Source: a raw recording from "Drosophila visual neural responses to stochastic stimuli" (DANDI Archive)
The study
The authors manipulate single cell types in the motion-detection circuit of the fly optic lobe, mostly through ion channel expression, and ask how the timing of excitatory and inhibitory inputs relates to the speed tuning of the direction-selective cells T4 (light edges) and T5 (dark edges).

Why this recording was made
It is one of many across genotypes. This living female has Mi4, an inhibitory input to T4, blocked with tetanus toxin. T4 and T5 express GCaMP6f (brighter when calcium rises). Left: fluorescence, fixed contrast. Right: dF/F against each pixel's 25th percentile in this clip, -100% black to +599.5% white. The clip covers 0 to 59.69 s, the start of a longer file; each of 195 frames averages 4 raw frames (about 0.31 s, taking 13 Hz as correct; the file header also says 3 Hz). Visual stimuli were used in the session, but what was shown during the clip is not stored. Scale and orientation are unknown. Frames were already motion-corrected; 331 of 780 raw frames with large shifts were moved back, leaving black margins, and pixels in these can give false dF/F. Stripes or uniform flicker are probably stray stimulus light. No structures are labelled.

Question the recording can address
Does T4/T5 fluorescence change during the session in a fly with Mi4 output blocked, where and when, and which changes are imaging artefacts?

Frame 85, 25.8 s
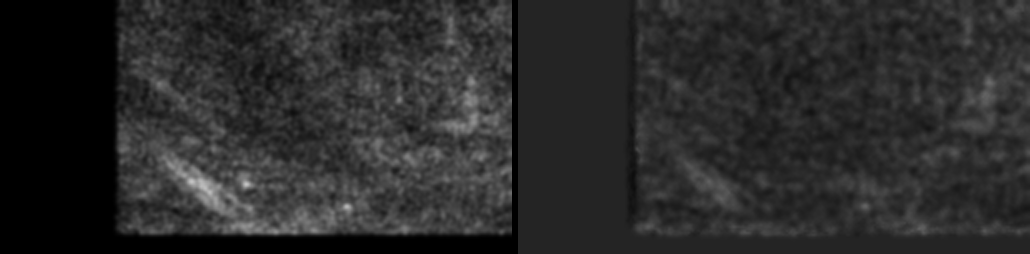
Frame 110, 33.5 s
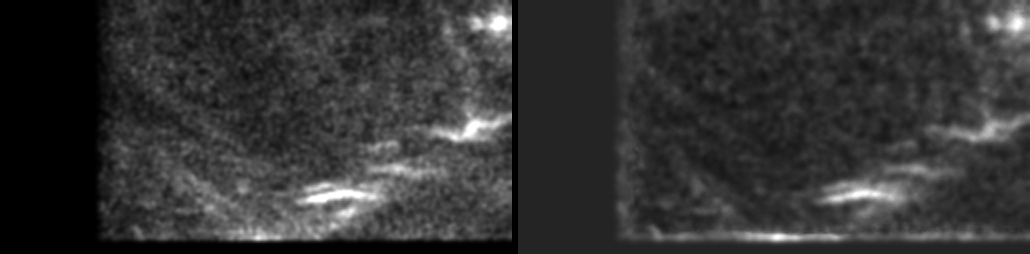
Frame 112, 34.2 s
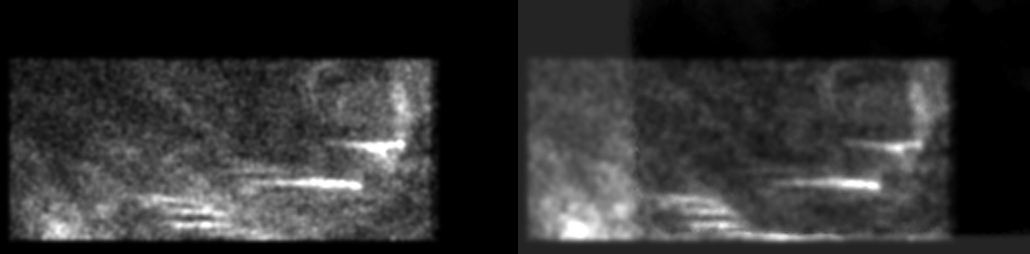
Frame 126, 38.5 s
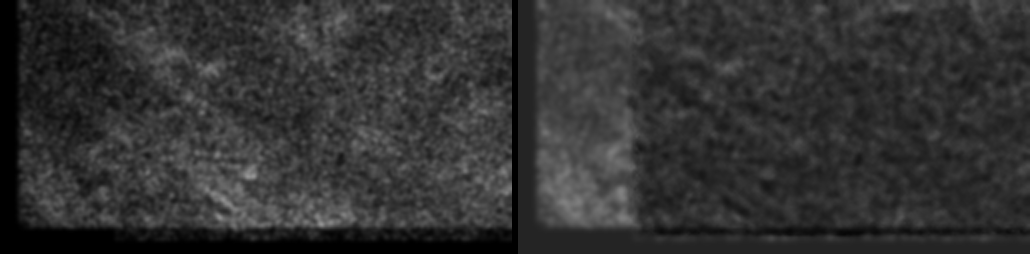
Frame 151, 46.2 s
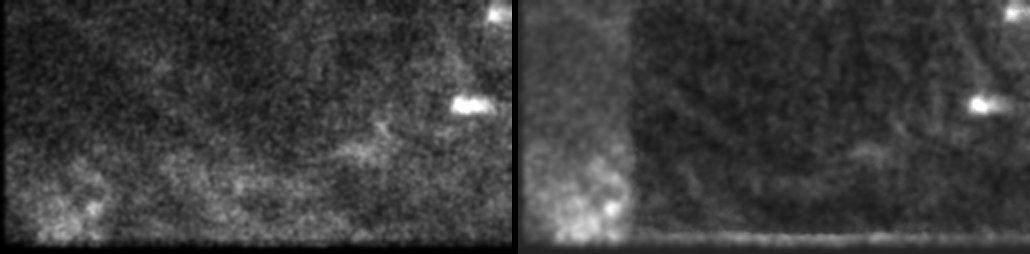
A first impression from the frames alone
The same bundle responds about equally when the sweep starts there and when it ends there. The bundle brightens about 1.8-fold near 23.4 s as the first site of one sweep, and about 1.9-fold near 47.7 s as the last site of a sweep in the opposite order. A single T4/T5 subtype with intact direction selectivity should favour one direction. Equal responses could mean an axon tract carrying several subtypes, or a T4 null-direction response enlarged by loss of Mi4 inhibition. Order and approximate amplitude come from the frames. The direction of motion and the cause are inference.

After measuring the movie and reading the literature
Fly neurite bundle brightens during two opposite sweeps
In one fly, a bundle of motion-sensing nerve fibres brightens in two of four sweeps of activity that run in opposite orders; both seem to be dark edges, which makes loss of Mi4 inhibition an unlikely cause, but which fibres respond is unresolved.

What the claim most needs could not be tested: no stimulus log, raw frames, repeats or matched control tract are available. What follows concerns one bundle in one fly.

In this fly, whose Mi4 neurons cannot release transmitter, an oblique bundle of T4/T5 neurites brightens 1.85-fold at 23.4 s and 1.91-fold at 47.7 s. The equality depends on where one measures: the second-to-first ratio is 1.03 for the whole bundle but 0.59 in its bright core. The order of activity does reverse: the bundle leads in the first event and comes last in the second, and latencies of 583 jointly active pixels correlate at -0.51.

The other movies suggest what the fly saw. All five show activity near frames 40, 79 and 112. In six of six flies the background rises near the first and third sweeps and falls near the second and fourth; in five it barely scales with fluorescence, so it is probably screen light. Light, dark, light and dark edges, with the second pair reversed, would fit. The fit is imperfect: some latency comparisons, including one in the control, do not follow it.

Raw brightness in the bundle region also rises 1.70-fold in the third sweep, but that rise spills in from neighbouring strands. Measured against its flanks, the bundle stands out in both dark-going sweeps (498 and 335) and in neither light-going one (-13 and 6). This points to dark-edge T5 fibres, although cell identity is inferred.

That weakens the Mi4 reading, since Mi4 is listed among inputs to T4 and not T5, and control sites also answer both dark sweeps. It does not exclude indirect effects.

Whether the same fibres answer twice is unresolved. Peaks lie at different positions across the bundle, yet at 30% of peak the first area lies entirely within the second. Each cell class has four directional subtypes, and chiasmal bundles hold fibres from several columns, so a mixed tract is my preferred account (0.5), with shared, weakly selective fibres next (0.3). One control neurite answered almost only one dark sweep.

The clip averages four raw frames, moved many back after motion correction, and shows one optical plane. Registration errors of up to half a pixel cannot make the peaks, but averaging could blur separate fibres together, and axial movement could change their relative brightness. I put artefact at 0.1 and the Mi4 account at 0.05. The nearest opened paper is PMC6338461. The source paper could not be opened.

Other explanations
1. The same fibres answer both dark edges (weak selectivity in neurites, or edges oblique to their preference): about 0.3. For: overlap of 0.72 at 30% of peak. Against: shifted peaks.

2. Loss of Mi4 inhibition enlarging a T4 null response: about 0.05. Against: no local bundle response in 2 of 2 light-going sweeps; Mi4 is listed among inputs to T4 and not T5; control sites also answer both dark sweeps (458 px; one punctum 292 and 92). Not excluded: indirect effects on T5.

3. Focus shift or registration making a false equality: about 0.1. Against: shared timing in 5 of 5 other flies and residual offsets of 0.5 px or less in the peak frames. Axial movement within the events is not measurable here.

4. Light from neighbouring strands: shown to produce the third-sweep rise in the bundle ROI; unlikely for the two main peaks, which are local.

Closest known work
Nearest: PMC6338461 (passages read). Same cells: four directional subtypes each of T4 and T5; Mi4 among T4 inputs; CT1 the only inhibitory columnar input to T5 dendrites. EM, not calcium in a tract. Left as new: only that one unlabelled tract in one Mi4-blocked fly brightens in two reversed sweeps.

PMC6797552 (passages read): second-chiasm bundles hold fibres from several columns. Anatomy only.

PMC13211874 (passages read): blocking C2 and C3 raises T4/T5 responses to non-preferred directions. Closest functional analogue; different neurons, known stimuli, selectivity measured.

PMC5047565 (passages read): terminals separate into layers by direction. Terminals, not a tract.

PMC7069908 (passages read): review of T4/T5 inputs and selectivity.

PMC5582866 (search abstract only): all T4 and T5 subtypes share a common directional mechanism.

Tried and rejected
The bright dot beside the bundle as fiducial: wandered in the peak frames; replaced by masked registration.

A free 2 px shift raised the 77-157 correlation from 0.67 to 0.83, but masked registration gives the same offset for both frames, so I did not accept it.

Fold change alone as evidence against a light-edge response: rejected, because the third sweep has a similar integral; replaced by bundle minus flank.

Median direction indices in other movies (0.25-0.39): threshold-biased and from different planes, not used as a genotype comparison.

The right-hand dF/F strip: low baseline from black margins, not used.

